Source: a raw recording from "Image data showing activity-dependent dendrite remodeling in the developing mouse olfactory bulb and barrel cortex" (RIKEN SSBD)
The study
Two-photon calcium imaging of the mouse olfactory bulb in the first postnatal week, when mitral cells prune their primary dendrites to a single glomerulus. The collection includes recordings without stimulus and amyl acetate trials at P6, in a control pup or in OSN-TeNT pups, whose olfactory sensory neurons express tetanus toxin light chain.

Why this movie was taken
It is one of several control odour trials, from a living P6 pup without the toxin. Mitral/tufted cells express GCaMP6f (dendrites; the glomerular layer is inferred). Top: fluorescence in grey, lightly smoothed. Bottom: dF/F of the same field, black (0 or less) through purple and orange to pale yellow (0.6 or more), against a running 120 s median, without background subtraction. Sustained changes may therefore be absorbed into the baseline. The strip is 509 x 16 µm, too thin for whole glomeruli, at 0.663 µm per pixel. There are 583 frames, 1.029 s apart, each the mean of 32 scans, covering 0 to 600 s. Amyl acetate (1/1000 per the archive, 1 in 100 per the file name) was given for some tens of seconds at unknown times. Wakefulness is not recorded. Motion and bleaching are uncorrected; movement and focus drift alter both panels, and fine speckle is noise.

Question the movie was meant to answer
Does calcium signal change along this strip during the trial and, if so, where, when and how synchronously?

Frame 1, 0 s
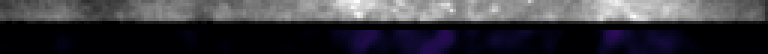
Mitral and tufted cells are the bulb's output neurons, and here their dendrites carry GCaMP6f, which brightens when calcium enters during spikes or synaptic drive. Olfactory sensory neurons expressing one receptor converge on a glomerulus and release glutamate onto these dendrites. The dendrites also excite one another through glutamate spillover and gap junctions, so cells sharing a glomerulus tend to fire together. At P6 many mitral cells are still pruning to a single primary dendrite, and other work shows that spontaneous activity generated within the bulb helps drive this. Because this control pup's sensory neurons can release transmitter, amyl acetate should recruit the glomeruli whose receptors bind it, on top of any spontaneous events.

At the outset the dendrites look close to rest. GCaMP6f fluorescence is uneven, strongest near the middle of the strip and in a second patch toward one end, probably where labelled dendrites are dense, perhaps in glomerular tufts. Those same two regions sit only slightly above baseline and the rest is near zero. This could be modest calcium activity or the tail of an earlier event, but early bleaching or a small focus shift would also show most in bright tissue. One frame cannot separate these, or show whether odour is present.

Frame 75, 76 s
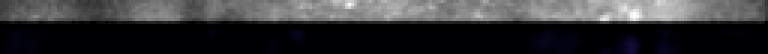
Two groups of mitral/tufted dendrites were active, in different ways. One, about 50 µm wide between two darker gaps, fired repeated short synchronous bursts. GCaMP6f there passed the 0.6 dF/F display limit at 13 s and again at 18 s, fell silent, then returned in a cluster from 35 to 61 s that peaked near 0.55 at 54 s and 0.5 at 60 s, with drops to baseline between bursts. It was at rest from 62 to 76 s. In other work, pups from P3 show glomerulus-specific spontaneous bursts that arise within the bulb from glutamate spillover between mitral cells (PMC11873734), and this pattern fits.

Across the narrow gap, a second group rose more weakly and smoothly. It began at 32 s while the first group was silent, reached about 0.17 dF/F at 35 s and lasted until about 41 s. It came on about 3 s before the first group joined, so it is not scattered light from that group. In another odour trial from this pup, one group responds strongly from about 31 s, so amyl acetate arriving near then could explain this rise. Tissue also shifted about 3 µm at 35 s, so movement may contribute to it.

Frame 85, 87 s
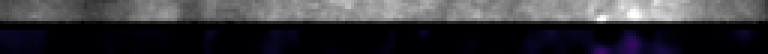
No glomerulus-sized group of dendrites fired in this interval: the roughly 50 µm group that was active earlier stayed at rest, so its burst has not recurred. The only sustained change is in two compact structures, each about 10 µm or less and some 20 µm apart, in the bright region toward one end. Their GCaMP6f signal crept up together, paused near 81 s, then reached a modest rise by 87 s, while most neighbouring tissue stayed near baseline.

Their size suggests thick dendrites or small tufted-cell bodies. If calcium is rising, gradually increasing firing or shared weak input could explain it, since a single GCaMP6f transient rises much faster. However, a bright punctum near mid-strip faded and moved toward the strip's edge by 87 s, so a small tissue shift may be bringing these two better into view. Such local change gives no clear sign of odour recruiting a whole glomerulus here.

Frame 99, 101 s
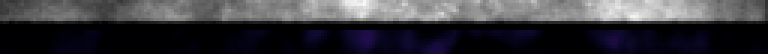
The same roughly 50 µm group of mitral/tufted dendrites fired again, in a train of four bursts. GCaMP6f began to rise at 89 s, passed the 0.6 dF/F display limit across more than 40 µm at 90 s and was almost at baseline by 92 s. It then jumped to about 0.4 at 93, 95 and 98 s, with troughs at 94 and 97 s, and was back at rest by 101 s. The falls are about as fast as the indicator allows, so firing stopped and restarted several times within ten seconds. Glutamate spillover and electrical coupling within one glomerulus could synchronise each burst, while depression or local inhibition may end it.

Tissue across the narrow gap rose only faintly during the largest burst, as expected from scattered light or weak shared input, and showed no rise of its own. The train therefore looks spontaneous rather than odour-driven.

Tissue borders shifted about 4 µm sideways by 100 s, and one of the two compact structures faded, favouring movement over calcium there. The weak mid-strip signal at 101 s is similarly ambiguous.

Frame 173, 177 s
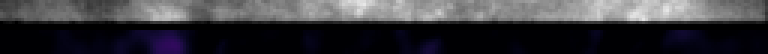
A second group of mitral/tufted dendrites, across the narrow gap, was activated again, and the first group fired several more bursts. The second group rose from 152 s to about 0.16 dF/F at 154–156 s and faded by 159 s, starting while the first group was at rest. This comes 120 s after its rise at 32 s, and in another odour trial from this pup one group responds at the same two times, so amyl acetate delivered at a fixed interval is the likeliest cause. Tissue also moved about 3 µm at 153 s, but unmoved neighbours did not brighten in step.

The first group burst at 133 s (about 0.5 dF/F) and 136 s, well before this. It then rose weakly to about 0.25 between 155 and 160 s, and fired sharp bursts at 165 s (nearly 0.6), 169, 172 and 176 s, with the signal almost at baseline between several of them. By 177 s only a weak signal remained. Odour may have eased it into firing, but similar trains occurred without any rise in the second group.

At 139–158 s the tissue shifted sideways while puncta near one end brightened, so that signal is probably movement.

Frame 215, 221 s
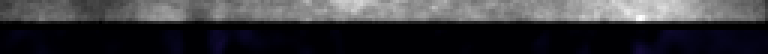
The first group of mitral/tufted dendrites fired only weakly in this interval. GCaMP6f lingered near 0.15–0.2 dF/F at 178–179 s, was at rest from about 182 to 188 s, flickered up to about 0.13 at 189 and 191–192 s, and was then quiet until two further weak bursts at 216 s and 219–220 s, the larger near 0.2. By 221 s it was back at baseline. The network therefore keeps producing small events after a strong train, perhaps because fewer cells are recruited while transmitter release or excitability is depressed. This is a guess, since nothing here reports either.

The second group, across the gap, showed no clear rise of its own, so these weak bursts need no odour.

A compact structure in the bright region near one end was raised at 199–213 s, but tissue borders had shifted several micrometres sideways. It dimmed as they shifted partly back by 221 s, so movement is likelier than sustained calcium entry.

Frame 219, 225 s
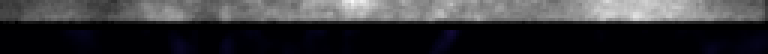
The same roughly 50 µm group of mitral/tufted dendrites fired one brief, synchronous burst and fell silent. GCaMP6f was at rest at 222 s, jumped across the whole group to about 0.4 dF/F at 223 s, was only slightly lower at 224 s and was back to baseline at 225 s. The group's dendrites thus rose together within a frame, probably through shared glutamate and electrical coupling. Firing must have ended around 224 s, since GCaMP6f takes a few hundred milliseconds to decay, and no residue remained. The rise is strongest beside the narrow gap, where it ends sharply, and fades toward the opposite border; activated dendrites may be denser on that side.

Tissue beyond the narrow gap rose only faintly and only during the burst, as scattered light or shared neuropil would produce. The burst came about 70 s after the second group's last rise, so a spontaneous origin within the bulb is likelier than a response to odour.

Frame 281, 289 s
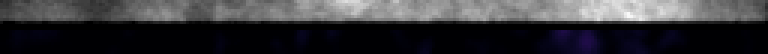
The first group of mitral/tufted dendrites fired a long series of small separate bursts, and the second group was activated a third time. GCaMP6f in the first group rose for about one frame each time, to roughly 0.3 dF/F at 240 and 242 s and 0.15–0.2 at 244, 249, 255, 261 and 267 s, and returned to baseline between most of them. The last four came about 5–6 s apart, as if the network recovered over a fixed time and then re-ignited, but a run this short could also be chance.

Across the narrow gap, the second group rose from 272 s to about 0.12 dF/F at 273–276 s and was fading by 278 s, while the first group reached only 0.15 at 276 s. This is again 120 s after its previous rise and again matches the response times in another trial from this pup, which strengthens an amyl acetate response. Both groups were near rest by 289 s.

The steadier mid-strip signal from about 235 to 265 s lay over the shifted side of a bright patch and vanished as tissue borders moved back by up to 10 µm, so movement is likelier than calcium entry. The weak signal at the edge of the bright end region from about 268 s is similarly suspect.

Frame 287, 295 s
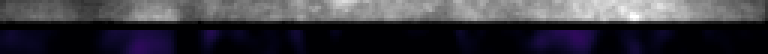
The first group of mitral/tufted dendrites fired one of its strongest bursts, held for about 3 s and then stopped abruptly. GCaMP6f was near rest at 290 s, reached about 0.5 dF/F at 291 s, passed the 0.6 display limit across about 20 µm at 292 s and 40 µm at 293 s, then fell to about 0.15 at 294 s and 0.1 at 295 s. Firing probably ended near 293 s and the indicator's decay followed. The widening saturation suggests continued firing reinforced by recurrent glutamate and gap junctions. Clipping prevents ranking it against the 90 s burst, which was as wide. All parts of the group rose together, so the widening need not be spreading activity.

At 293 s tissue on both sides, as far as mid-strip, rose weakly while the gap's edge stayed dark. Scattered light from so bright a source could do this, and weak co-activation is also possible. The bright end region's faint signal predates the burst and remains suspect. The burst came about 20 s after the second group's response had started, and earlier strong bursts came at other delays, so a direct odour trigger is doubtful.

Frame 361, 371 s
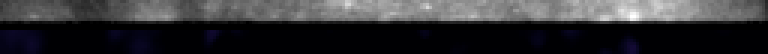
The first group of mitral/tufted dendrites fired two strong bursts and several weaker ones, then fell silent. After its burst ended at 294 s, GCaMP6f began to build at 305 s, passed the 0.6 dF/F display limit at 308 s and declined over 3 s, with further bursts of about 0.3 at 312 s and 0.23 at 316 s. It was at rest until another abrupt burst at 335 s, which reached nearly 0.5 within one frame, then showed a minor rise at 344 s and a weaker burst of 0.25 at 351 s. From about 353 to 371 s nothing but flicker remained. Bursts in a cluster became smaller, as synaptic depression or growing inhibition would predict, yet the 335 s burst followed about 19 s of quiet, so the group can recover within that time.

The 308 and 335 s bursts rose at different speeds, slow recruitment in one and near-simultaneous firing in the other. Tissue across the gap rose only faintly along with the strongest bursts and never alone, so no odour response is evident here. Landmarks moved back about 5 µm by 322 s as the signal at the edge of the bright end region disappeared, which supports a movement origin for it.

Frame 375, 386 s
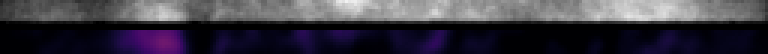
The first group of mitral/tufted dendrites ended a quiet spell of about 25 s with a run of growing bursts. GCaMP6f was near rest from 371 to 378 s, rose to about 0.3 dF/F at 380 s, dipped to 0.13 at 381 s, reached 0.36 at 382 s and passed the 0.6 display limit across nearly 30 µm by 384 s. It was down to about 0.1 at 385 s and slightly higher, near 0.2, at 386 s, so firing stopped abruptly and then resumed weakly. The dip shows that this was not one smooth build-up. Each burst may have left the network more excitable, through residual glutamate or facilitated release, until most cells fired together, but this is a guess. Clipping prevents ranking it against earlier bursts.

Tissue moved by only 1–2 µm during the run, so movement cannot explain such local brightening. It may contribute to the faint mid-strip rises at 386 s. The second group showed only the faint rise expected beside so bright a burst, and the run came about 110 s after its last response, so it is probably spontaneous.

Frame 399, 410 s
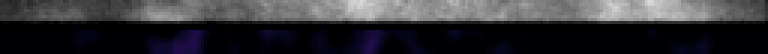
The second group of mitral/tufted dendrites was activated a fourth time, while the first group wound down. The first group rose once more to about 0.3 dF/F at 387 s, kept a tail near 0.13 until 390 s and was close to rest from 391 s, apart from one small rise of 0.14 at 407 s. That tail outlasts the indicator's decay, so weak firing probably continued.

Across the narrow gap, the second group rose between 393 and 394 s to about 0.12 dF/F, held for about 3 s and faded by 399 s, with the first group almost silent. This is again 120 s after its last rise and again coincides with a response in another odour trial from this pup. Tissue had by now moved several micrometres in the opposite direction to its position at the 153 and 273 s rises, yet the same dendrites brightened, which argues against movement. Amyl acetate reaching sensory neurons for this glomerulus is the best explanation, although delivery times are not recorded.

Landmarks shifted about 6 µm between 386 and 402 s. The thin signal at the gap's edge and the persistent mid-strip signal, on the shifted side of the bright patch, are therefore probably not calcium entry.

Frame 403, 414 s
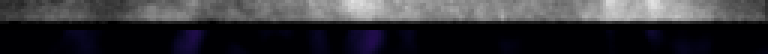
The first group of mitral/tufted dendrites fired another strong burst, this time brief and almost without build-up. GCaMP6f was at rest in the group's core at 411 s, reached about 0.6 dF/F at its brightest point at 412 s with a rise about 35 µm wide, fell to about 0.2 at 413 s and was gone by 414 s. Unlike the bursts that built over seconds, the cells were probably recruited together by shared input and coupling, then stopped firing within about a second, leaving mostly indicator decay. The signal was strongest toward one long edge of the strip, so the most active part of this presumed glomerulus may extend beyond the imaged band.

The persistent signals at the gap's edge and mid-strip outlasted the burst, supporting a displacement origin. Weak rises on both sides at 412 s are probably scattered light or slight co-activation; puncta that came and went at 411 and 413 s suggest small focus changes. The burst came nearly 20 s after the second group's response, which had already ended, so odour probably did not trigger it directly.

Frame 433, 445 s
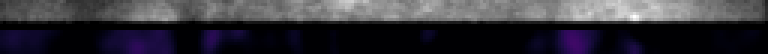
The first group of mitral/tufted dendrites fired another strong burst only about 8 s after the last, then was near rest from 421 to 443 s. GCaMP6f jumped within a frame to about 0.45 dF/F at 420 s, strongest beside the narrow gap and fading toward the opposite border, and was gone by 421 s. The network can therefore re-engage the same cells quickly, without a long recovery. By 445 s a weak rise of about 0.1 filled most of the group. It had brightened since 440 s with little further shift, so weak renewed firing is possible, though focus change could also do this.

Landmarks moved back several micrometres between 425 and 433 s. The sustained rise from about 428 s at the edge of the bright end region follows that shift, so displacement is likelier than calcium entry. The mid-strip patch brightened at 425 s alongside distant puncta, suggesting focus change. The second group stayed near baseline throughout, so nothing here points to a fresh odour delivery, and the 420 s burst is probably spontaneous.

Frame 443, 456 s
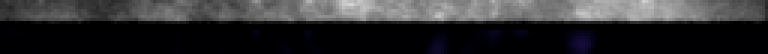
The first group of mitral/tufted dendrites fired another very strong burst, then a moderate one about 5 s later. GCaMP6f rose from about 0.1 dF/F at 445 s to beyond the 0.6 display limit across a core of about 20 µm at 447 s, was still near 0.58 at 448 s, and was nearly back to rest by 451 s. It jumped again to about 0.4 at 452 s, halved at 453 s, rose slightly to 0.18 at 454 s and was gone by 455–456 s. The return from rest needs renewed firing, and the small rise at 454 s suggests a little more after that. Shared excitation could re-engage the group, while depression or inhibition might keep the later bursts smaller.

Dendrites across the gap rose only faintly with the bursts and never alone, so even these did not clearly recruit them. The signal in the bright end region faded as landmarks moved back about 4 µm, supporting displacement. The bursts came about a minute after the second group's last response, so they are probably spontaneous.

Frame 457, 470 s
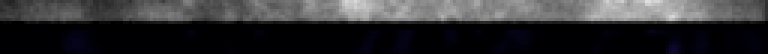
The first group of mitral/tufted dendrites fired one more very short burst and then fell silent. GCaMP6f went from rest at 456 s to nearly 0.4 dF/F at 457 s and was back at baseline by 458 s, so firing rose and stopped within about a second. It was the third burst in about ten seconds, and roughly as large as the one at 452 s, so a cluster does not always weaken steadily. From 458 to 470 s only flicker remained, as at 463–465 s. Synaptic depression, local inhibition or simply less input could cause this pause, and nothing here separates these.

No other group clearly fired. The signal at the edge of the bright end region vanished by 461 s as landmarks moved several micrometres, further evidence for displacement. The compact structures reappeared at 468–470 s after this shift, as expected if they moved back into view. The mid-strip patch flickered at 458 and 465 s, probably through movement or focus. The second group shows no independent rise, so no odour response is evident.

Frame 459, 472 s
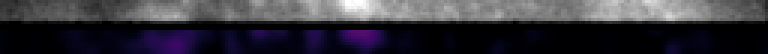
The first group of mitral/tufted dendrites ended its pause with a modest burst, and dendrites near mid-strip brightened about a second later. GCaMP6f in the group rose from rest at 470 s to about 0.2 dF/F at 471 s, across nearly its full width, then roughly halved by 472 s, with most of the residue beside the narrow gap. Firing had probably largely stopped by then, leaving indicator decay or weak activity on that side.

At 472 s a mid-strip patch about 25–30 µm wide reached about 0.15 dF/F, some 130 µm from the group, with fainter patches between them. It hugs one long edge and lies on tissue that is always bright. The same patch brightened just as much at 23–26 and 137 s, when the group was at or near rest, and the strip's fine texture changed slightly at 472 s, so movement across the strip or in focus is likelier than a second group firing a second later. One event cannot exclude activity. The second group across the narrow gap rose only faintly, and its last response was about 80 s earlier, so odour is an unlikely cause.

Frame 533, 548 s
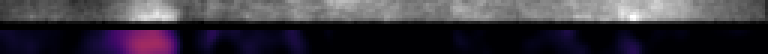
Both groups of mitral/tufted dendrites were active after about 40 s of near silence. The first group's small burst faded by 477 s and it stayed at rest until about 515 s. The second group, across the narrow gap, then rose from 513 s to about 0.1 dF/F at 515–517 s and faded by 520 s, before the first group showed a weak burst of 0.17 at 516 s. This is its fifth rise, each 120–121 s after the one before, and another odour trial from this pup has responses at all five times. Regular amyl acetate delivery is therefore the best explanation. The tissue hardly moved here, so movement cannot account for it.

The first group then showed small rises at 520, 533 and 539 s, a burst of 0.3 at 542 s, and from 544 s a sustained train that peaked near 0.5 at 546 s and was still about 0.25 at 548 s. That train began 30 s after the second group's response and looks like its usual clustered spontaneous firing.

The mid-strip patch brightened again at 478 s with the first group at rest, so the link suggested by its rise at 472 s is weaker. Its other signals accompanied shifts of several micrometres and are probably displacement.

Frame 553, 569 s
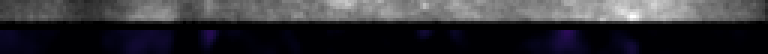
The first group of mitral/tufted dendrites stopped firing soon after 548 s and stayed at rest for most of this interval. GCaMP6f fell from about 0.26 dF/F to 0.1 at 551 s and a faint residue at 552 s, and stayed at baseline until 567 s. Landmarks barely moved, so this fall reflects calcium clearance after firing ended. The decline over 3–4 s is slower than the indicator's own decay, so firing probably tapered before it stopped. A weak burst of about 0.13 then came at 568 s, and the faint signal that fills the group at 569 s is its tail.

Signals across the narrow gap, at the edge of the bright end region and in the compact structure there persisted while the group went quiet. They are not tied to its bursts, and tissue held in a displaced position explains them better than continuous firing, although steady local activity is not excluded. The second group shows no fresh rise, so nothing here indicates odour recruitment.

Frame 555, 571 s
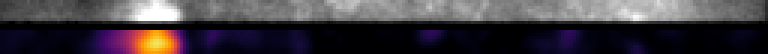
The first group of mitral/tufted dendrites fired another strong burst that was still intensifying at 571 s. GCaMP6f jumped from about 0.05 dF/F at 569 s to about 0.4 at 570 s, then to about 0.55 across the brightest part of a roughly 30 µm core. Landmarks hardly moved, so calcium entry explains this. The quick recruitment and further rise suggest that many cells started together and kept firing, probably through shared input, recurrent glutamate and gap junctions. The weak burst at 568 s, about two seconds earlier, may have been a failed or partial start of the same event, as small events before strong ones would be expected in a network recruited by recurrent excitation.

The signal again peaks beside the narrow gap and toward one long edge, as at 412 s, so the same part of the presumed glomerulus probably dominates each time.

Dendrites across the gap, mid-strip and near the far end showed only their earlier weak signals, so no second group joined. The burst began 56 s after the second group's last response, so it is probably spontaneous.

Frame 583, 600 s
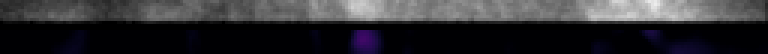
The first group of mitral/tufted dendrites wound down from its strong burst with two smaller ones and was then almost silent to the end. GCaMP6f declined from about 0.4 dF/F at 572 s to near baseline at 576 s, jumped to nearly 0.3 at 577 s, rose slightly at 579 s and was at rest from 580 s, apart from one weak rise of about 0.1 at 595 s near the narrow gap. The slow decline after 571 s shows firing tapering, while the 577 s burst needs renewed firing.

Tissue moved roughly 6–8 µm after 573 s and stayed displaced. The mid-strip signal, sustained to 600 s, lies on that bright patch, which now spans the strip's width instead of one edge. Movement therefore explains it better than continuous firing.

Over the trial the two groups behaved differently. The first burst synchronously and irregularly, as spontaneous activity within the bulb would. The second rose weakly at about 120 s intervals, as repeated amyl acetate delivery would produce, although no record of the odour confirms it.

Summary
Mitral and tufted cells send dendrites into glomeruli, where sensory glutamate, glutamate spillover and gap junctions can make cells fire together. Two neighbouring groups in this strip behaved differently. The first, about 50 µm wide and probably part of one glomerulus, fired more than 50 short bursts, in clusters separated by silences of about 15–45 s. Its strongest bursts, at 13, 18, 90, 292–293, 308, 384, 412 and 447 s, reached or passed 0.6 dF/F; many others were 0.1–0.5. Most ended within one to three seconds, so calcium cleared quickly once firing stopped. The second, across a narrow gap, rose weakly (about 0.10–0.17 dF/F) for 6–9 s at about 32, 152, 273, 393 and 514 s, each time starting while the first was silent or nearly so. Signals at mid-strip and near one end mostly tracked tissue displacement.

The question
Yes: calcium changes in two places. The first group's parts rise together within a frame, although one-second sampling cannot resolve their order. Its bursts show no convincing lock to the second group's rises. It did rise weakly 2–3 s after four of the five, but comparable coincidences occur at other times. This fits the glomerulus-specific spontaneous activity described in pups from P3 onward, which is generated in the bulb by dendritic glutamate release (PMC11873734). The second group's five rises are 120–121 s apart and are its largest independent signals. They appear in raw fluorescence and recur despite opposite tissue displacements. Another amyl acetate trial from this pup has a strong local response at the same five times, within about 2 s. Regular odour delivery is therefore the likeliest cause, and the second group is probably a weakly responsive glomerulus. Movement coincided with some rises, and no odour record confirms the timing. The running baseline could hide a sustained response.

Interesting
1. Spontaneous and odour-linked activity may occupy neighbouring glomeruli with different time courses: sharp bursts of a second or two in one, smooth rises of several seconds in the other. Confidence is moderate. Test: log odour times, add blank air trials, and compare control with OSN-TeNT pups, where only the second kind should disappear.

2. Activity in the first group repeatedly peaked beside the narrow gap and faded toward the opposite border. Active dendrites may be unevenly distributed within the glomerulus. The pattern is fairly certain, its cause much less so; labelling density or the focal plane could produce it. Test: volumetric imaging with a structural marker.

3. Bursts started in two ways, by build-up over seconds (291–293, 305–308 s) or within one frame (13, 335, 412, 420 and 457 s), and their size did not depend on the preceding interval. Recurrent excitation might dominate the first kind and shared input the second, with no simple recovery rule. Confidence is low. Test: faster imaging with block of glutamate receptors, gap junctions or inhibition.

